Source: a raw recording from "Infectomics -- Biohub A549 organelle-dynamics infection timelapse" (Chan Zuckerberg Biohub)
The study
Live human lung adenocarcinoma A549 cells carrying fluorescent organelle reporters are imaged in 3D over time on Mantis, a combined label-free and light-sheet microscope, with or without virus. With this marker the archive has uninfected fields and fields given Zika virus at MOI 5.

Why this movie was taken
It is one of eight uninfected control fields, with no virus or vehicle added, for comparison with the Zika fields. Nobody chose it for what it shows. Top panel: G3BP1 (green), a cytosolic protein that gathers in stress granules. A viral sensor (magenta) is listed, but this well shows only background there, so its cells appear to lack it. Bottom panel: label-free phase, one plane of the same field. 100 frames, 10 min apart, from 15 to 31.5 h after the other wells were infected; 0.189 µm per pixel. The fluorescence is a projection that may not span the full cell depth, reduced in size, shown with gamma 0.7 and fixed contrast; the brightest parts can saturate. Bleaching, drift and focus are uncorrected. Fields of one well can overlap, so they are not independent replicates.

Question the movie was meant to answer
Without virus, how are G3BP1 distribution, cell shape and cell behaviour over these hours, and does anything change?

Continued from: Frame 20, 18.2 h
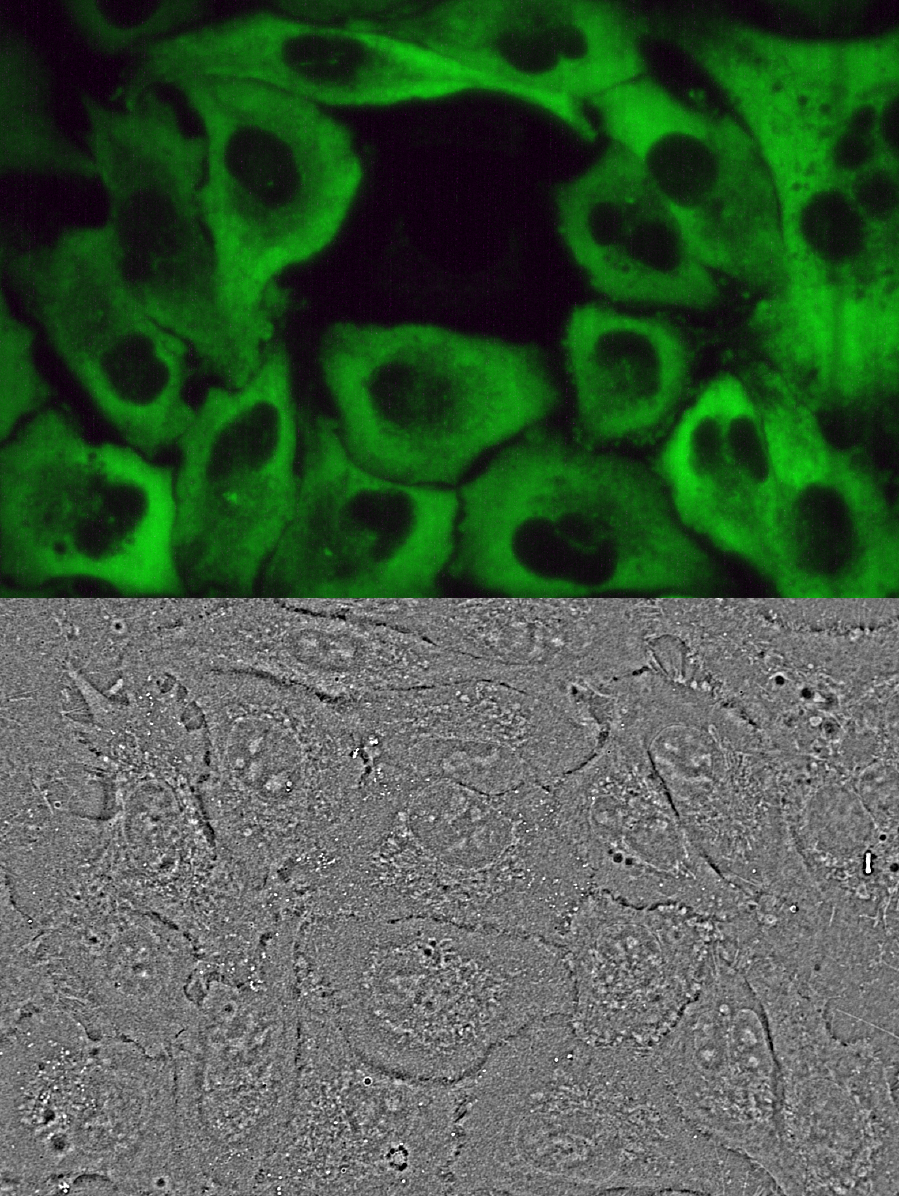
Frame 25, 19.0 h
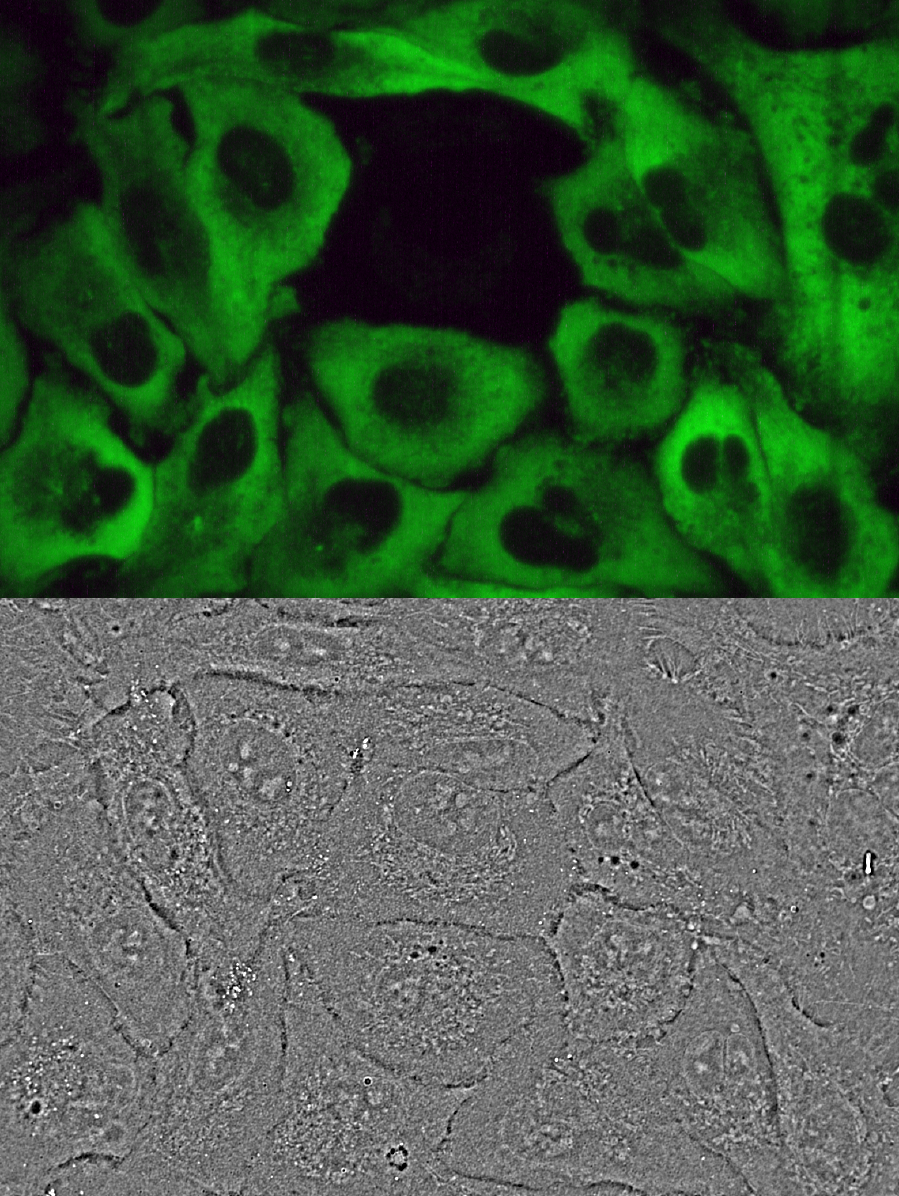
The layer stays in interphase, with cells mainly reshaping their edges, and mitoses remain paused. The dim cell at the left narrows along its long axis: in phase it pulls in the broad, spiky margin on its outer side, and by 18.8 h a clear cleft separates it from the neighbour below. This is probably adhesion release and cortical contraction, since it stays flat and keeps its nuclear exclusion. The crescent-nucleus daughter now has a smoother outline and a less indented nucleus, completing most of its slow recovery.

Beside the angular daughter, a neighbour's round nucleus becomes elongated against their shared border, perhaps squeezed as the cells crowd or overlap. Phase still shows a border between the low-expressing central nuclei, again favouring two cells.

The spindle-shaped cell and its neighbour each keep one main G3BP1 focus near the nucleus. Such persistent, solitary foci suggest a centrosome-region structure more than stress granules; surrounding G3BP1 remains dispersed.

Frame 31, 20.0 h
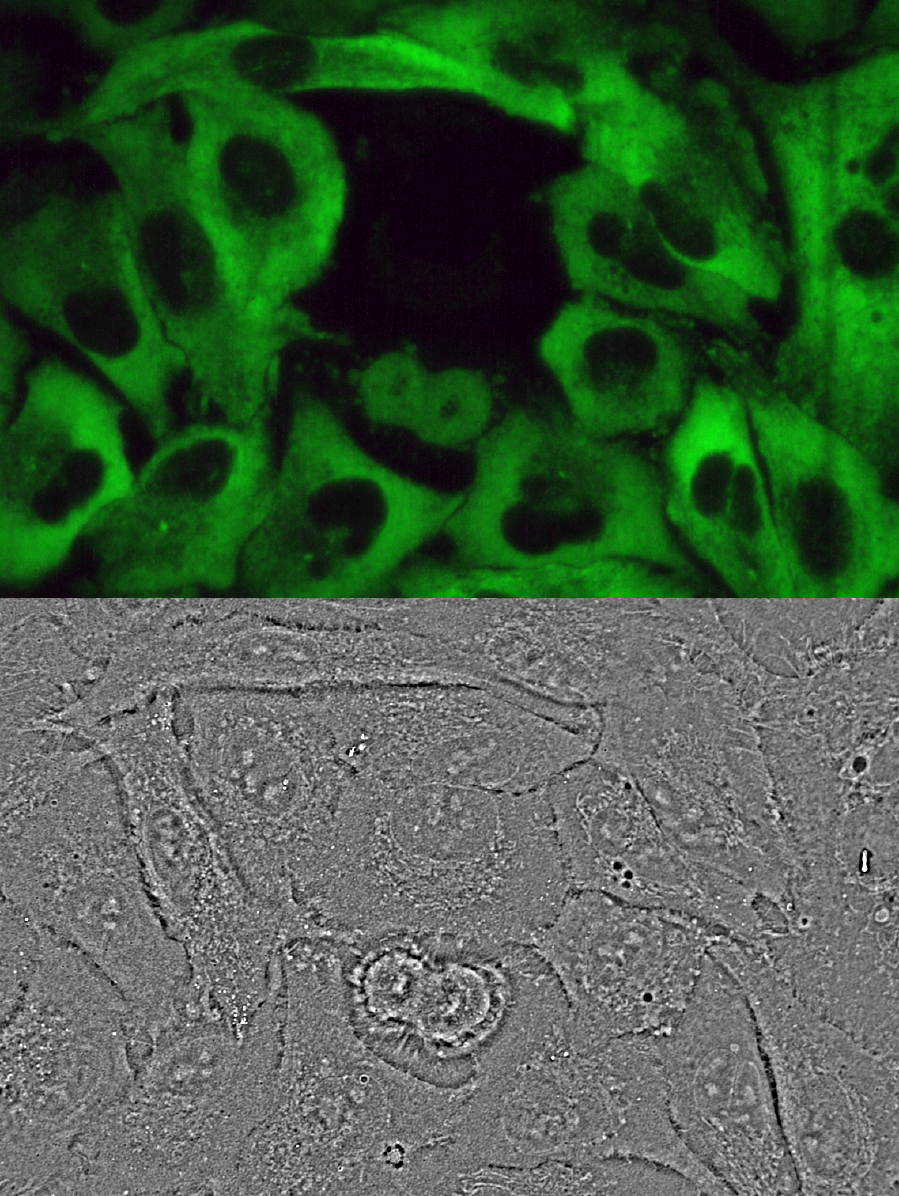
Mitosis resumes: the broad, flat cell below the low-expressing pair divides, ending the pause. It is still spread at 19.3 h, then draws in its margin while its nuclear void, now indented, remains. By 19.7 h G3BP1 has entered that space, fitting envelope breakdown. At 19.8 h the cell is a sphere with a narrow G3BP1-poor bar, probably the metaphase plate; ten minutes later two blebbing daughters lie on either side of that plane. Envelope breakdown to anaphase therefore took roughly 10 to 30 minutes. Each daughter has a small G3BP1-poor patch with a brighter centre, perhaps a ring-shaped chromosome mass seen end-on.

Retraction fibres still span the vacated footprint, probably anchoring the daughters for respreading. Their dimness need not mean G3BP1 loss, since the projection may miss part of these taller cells.

The long upper cell's border tightens into a smooth edge, suggesting contractile tension. The solitary foci in the two lower-left cells persist, but no stress-granule response appears, even through division.

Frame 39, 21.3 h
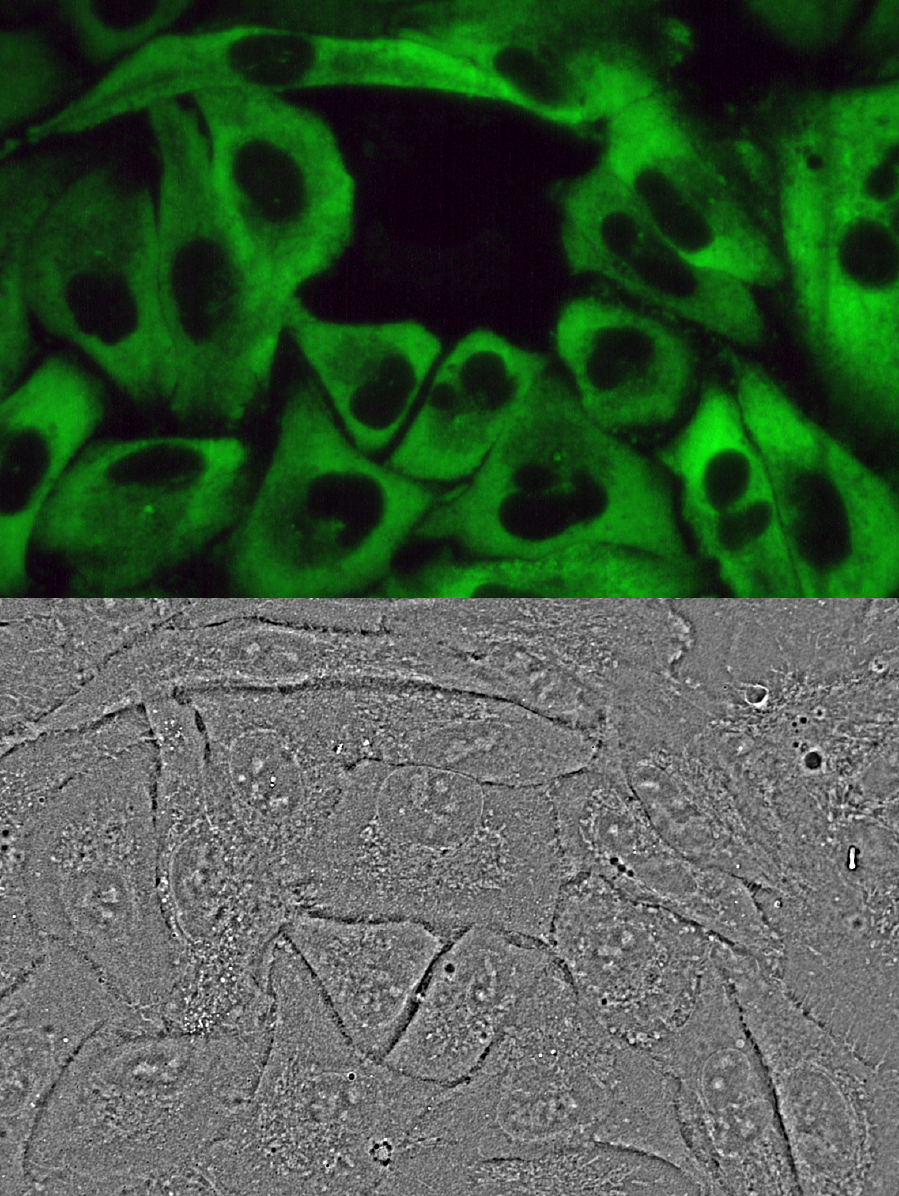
The latest division has succeeded, and its daughters are re-entering interphase. By 20.2 h they had lost their blebs and regained small, irregular G3BP1-poor nuclei. By 20.5 h they had flattened into much of the mother's footprint, and their nuclei then enlarged, so respreading is fast and later nuclear growth slower. Their G3BP1 now approaches neighbouring levels, supporting the idea that mitotic dimness reflected cell height rather than protein loss. One daughter became triangular, perhaps shaped by retained adhesions. The other's curved nucleus now appears as a large and a small G3BP1-poor area; a lobe, micronucleus or vacuole could explain the small one.

The spindle-shaped cell, a daughter of the first division, has spread into a broad cell at the lower left. Its nucleus has flattened beneath a straightened upper margin, and a gap opens between it and its pointed neighbour, suggesting edge tension and weakened contact. The brightest neighbour again raises a ruffle at 21.2 h, with a cluster of G3BP1-free inclusions, dark in phase, just behind it, again probably macropinosomes.

No other clear mitosis appears. The lower-left cell's solitary focus persists amid dispersed G3BP1, with no stress-granule response.

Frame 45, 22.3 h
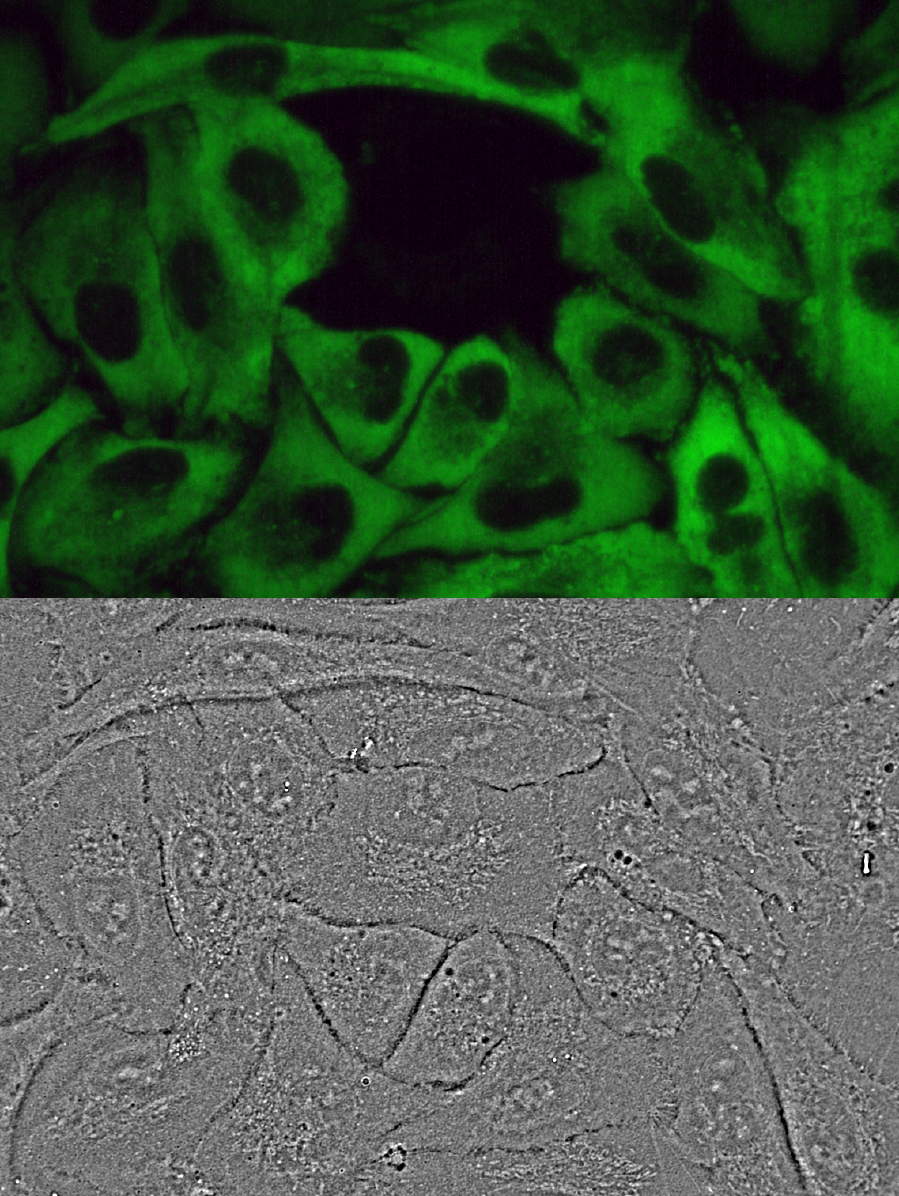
The layer stays in interphase, with no cell entering mitosis, and the cells mainly crawl and reshape their edges. The long upper cell withdraws its left tip, probably by releasing adhesion there, while the slit between two cells below it closes. The ruffled cell at the bottom advances into the gap beneath its neighbours, and the brightest cell, at the right, pushes out a new protrusion by 22.2 h. Actin-driven protrusion probably drives both.

Nuclei also change shape. In the broad cell just below the latest daughters, a smaller G3BP1-poor area above the main nucleus fades, leaving one bean-shaped void. The curved-nucleus daughter's small area comes to lie against its main nucleus, then grows faint. Lobes moving or reshaping could explain both, but softer focus leaves micronuclei or vacuoles possible.

The brightest cell's large new inclusion faded from the G3BP1 image within 10 minutes, while smaller dark inclusions remain in phase farther from the margin. It may have shrunk or moved inward, as a macropinosome would. The lower-left focus persists, yet G3BP1 remains dispersed without an evident stress-granule response.

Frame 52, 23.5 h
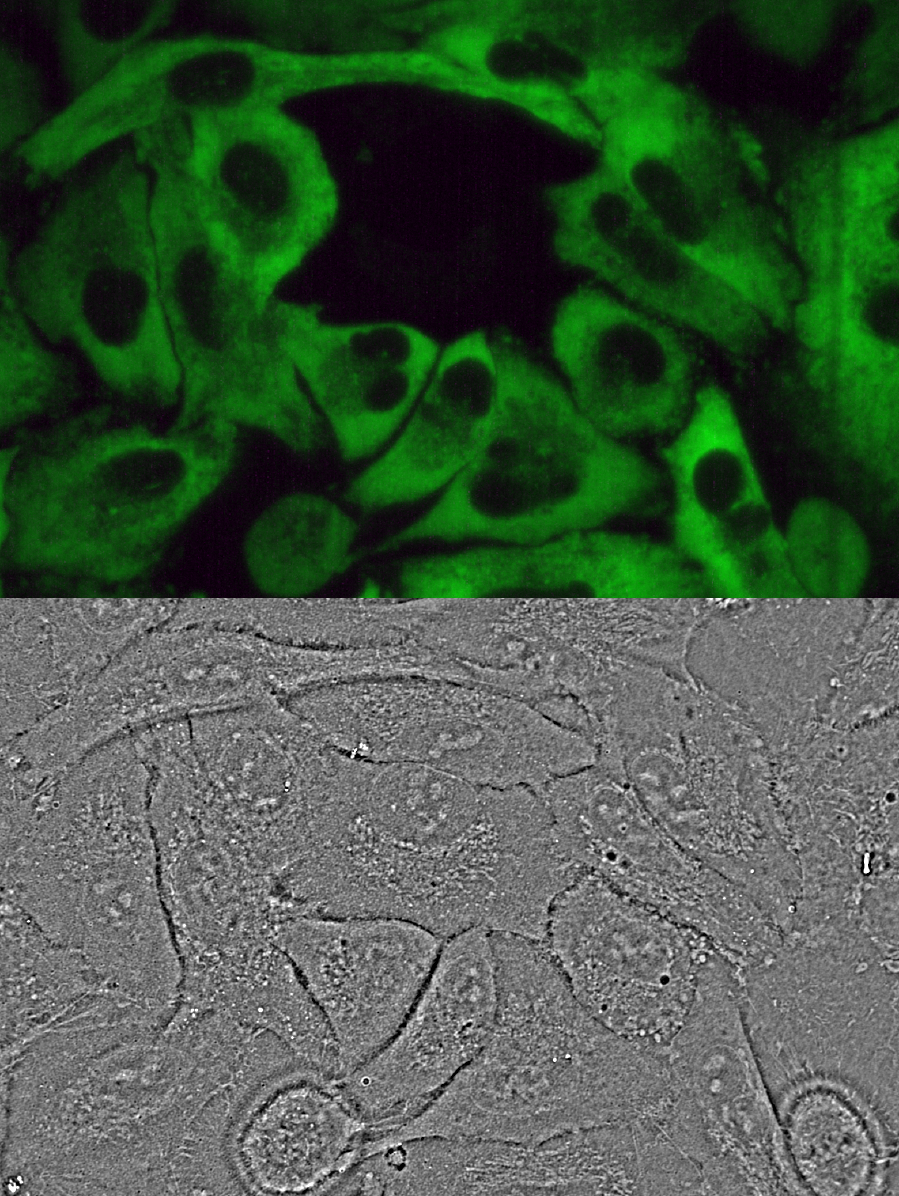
Two more cells are entering mitosis, well apart and about 10 minutes out of step. The cell beside the bright bilobed-nucleus one is still flat with a clear nucleus at 23.0 h. By 23.2 h it has drawn in its long tip and G3BP1 fills the nuclear void; it is then a compact body fringed by retraction fibres. The lower-left cell's pointed neighbour keeps its nucleus until 23.2 h, shrinks to a four-cornered body without a void by 23.3 h, and is a sphere at 23.5 h, tethered toward neighbours by thin strands. Envelope breakdown and cortical contraction probably underlie both, although neither shows a metaphase bar or furrow yet. Neither is a daughter of a division seen earlier in the movie.

In interphase cells, the triangular daughter's nucleus now shows two G3BP1-poor lobes, and the angular daughter's neighbour gains a small round area beside its elongated nucleus. The broad cell's second area reappears too, so lobes moving through the imaged depth seem likelier than stable micronuclei. The lower-left cell's solitary focus is still visible below its flattened nucleus. G3BP1 elsewhere remains dispersed, without stress granules.

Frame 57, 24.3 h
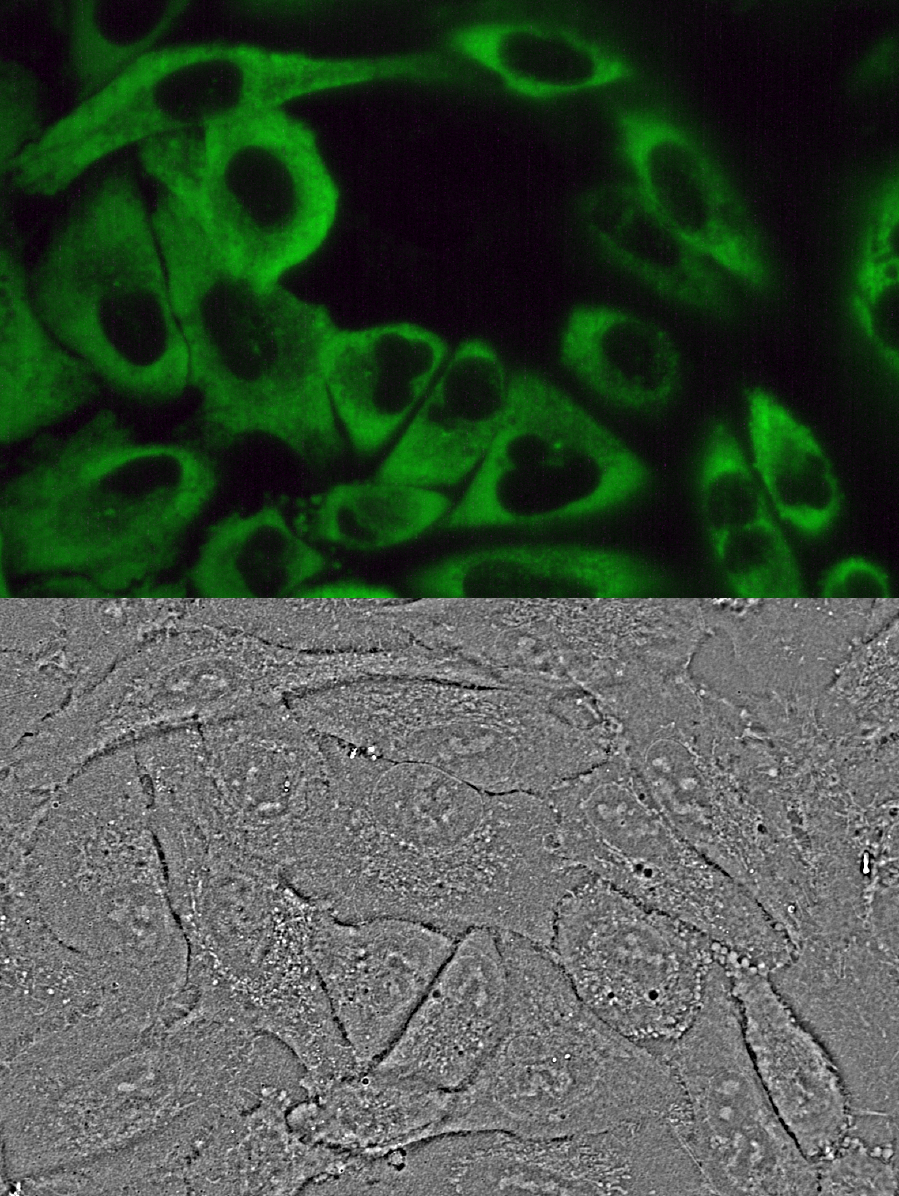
Both mitoses have succeeded, confirming the earlier suspicion, and their daughters are returning to interphase. The cell beside the bright bilobed-nucleus one became a blebbing, dividing body by 23.7 h; the lower-left cell's pointed neighbour was still a sphere then, furrowed at 23.8 h and had split by 24.0 h. Each took roughly 30 minutes from losing its nuclear void to dividing, so their 10-minute offset persisted. The first cell's upper daughter elongated along its neighbour while an irregular G3BP1-poor nucleus re-formed. The other pair also flattened and regained nuclei by 24.3 h, with small G3BP1-positive bodies between them, probably shed blebs or remnants.

The abrupt G3BP1 loss from outer cytoplasm on the right at 24.3 h is probably a shift in imaged depth, because phase shows those cells still spread. At this depth, the triangular daughter's and broad cell's nuclear lobes appear joined, favouring lobed nuclei over separate ones. The lower-left cell keeps its focus and the few others remain isolated, with no evident stress-granule response.

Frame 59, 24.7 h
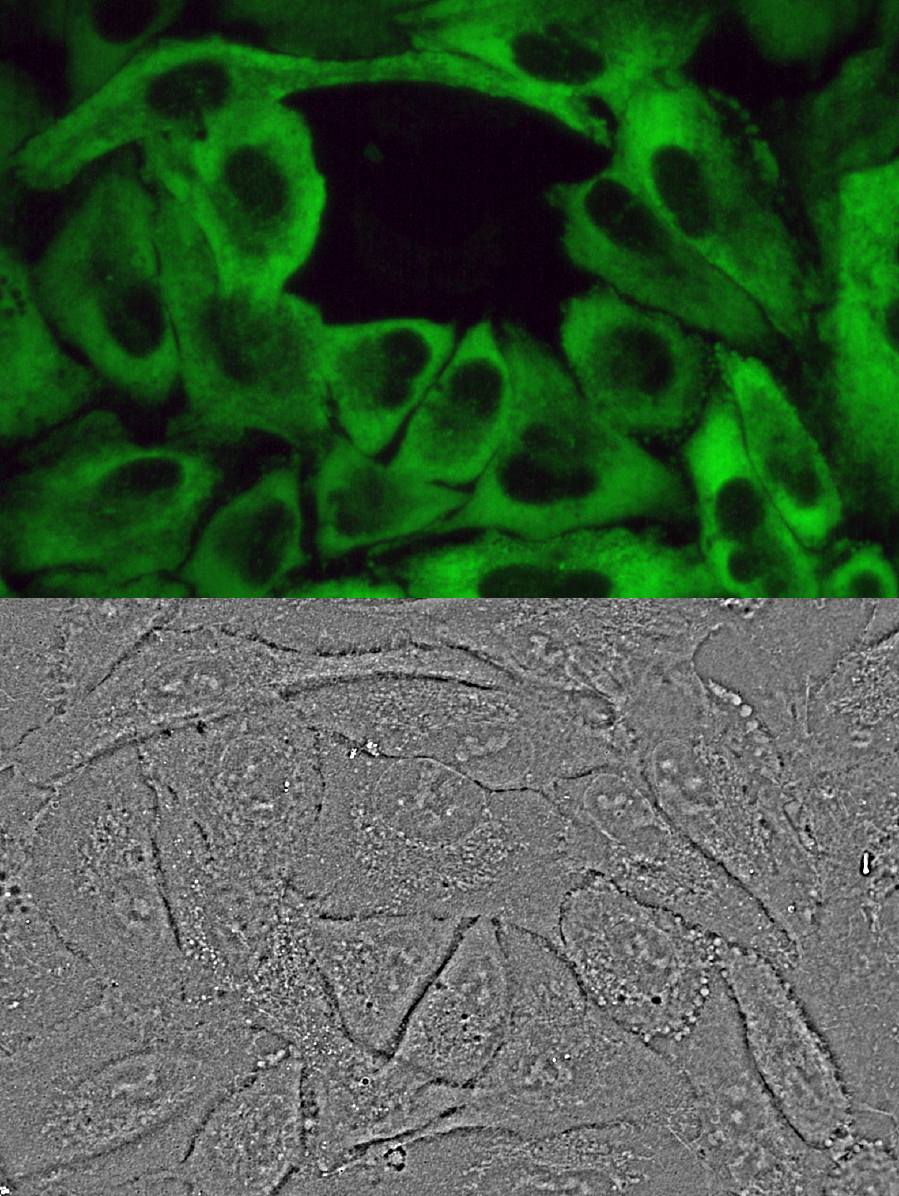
The newest daughters keep spreading and rebuilding interphase nuclei, and no other cell rounds up. The upper daughter beside the bright bilobed-nucleus cell lengthens along that neighbour, and its irregular, C-shaped G3BP1-poor nucleus becomes a broader oval by 24.7 h, as expected if lobes merge or swell during nuclear import, although softer focus may smooth the outline. Small G3BP1-positive bodies fringe its tip, where phase shows beads, probably retraction remnants or shed blebs. The pointed neighbour's daughters, beside the lower-left cell, draw apart: the left one becomes a tapered, flat cell, and the bodies between them largely fade from view.

G3BP1 is again seen throughout the right-hand cells, confirming that its abrupt loss was a change in imaged depth. The border between the low-expressing nuclei persists in phase, further supporting two cells. Small G3BP1-free inclusions, dark in phase, appear in the cell at the left margin, probably fluid-filled vacuoles. Perinuclear foci are fainter, and no stress-granule response appears.

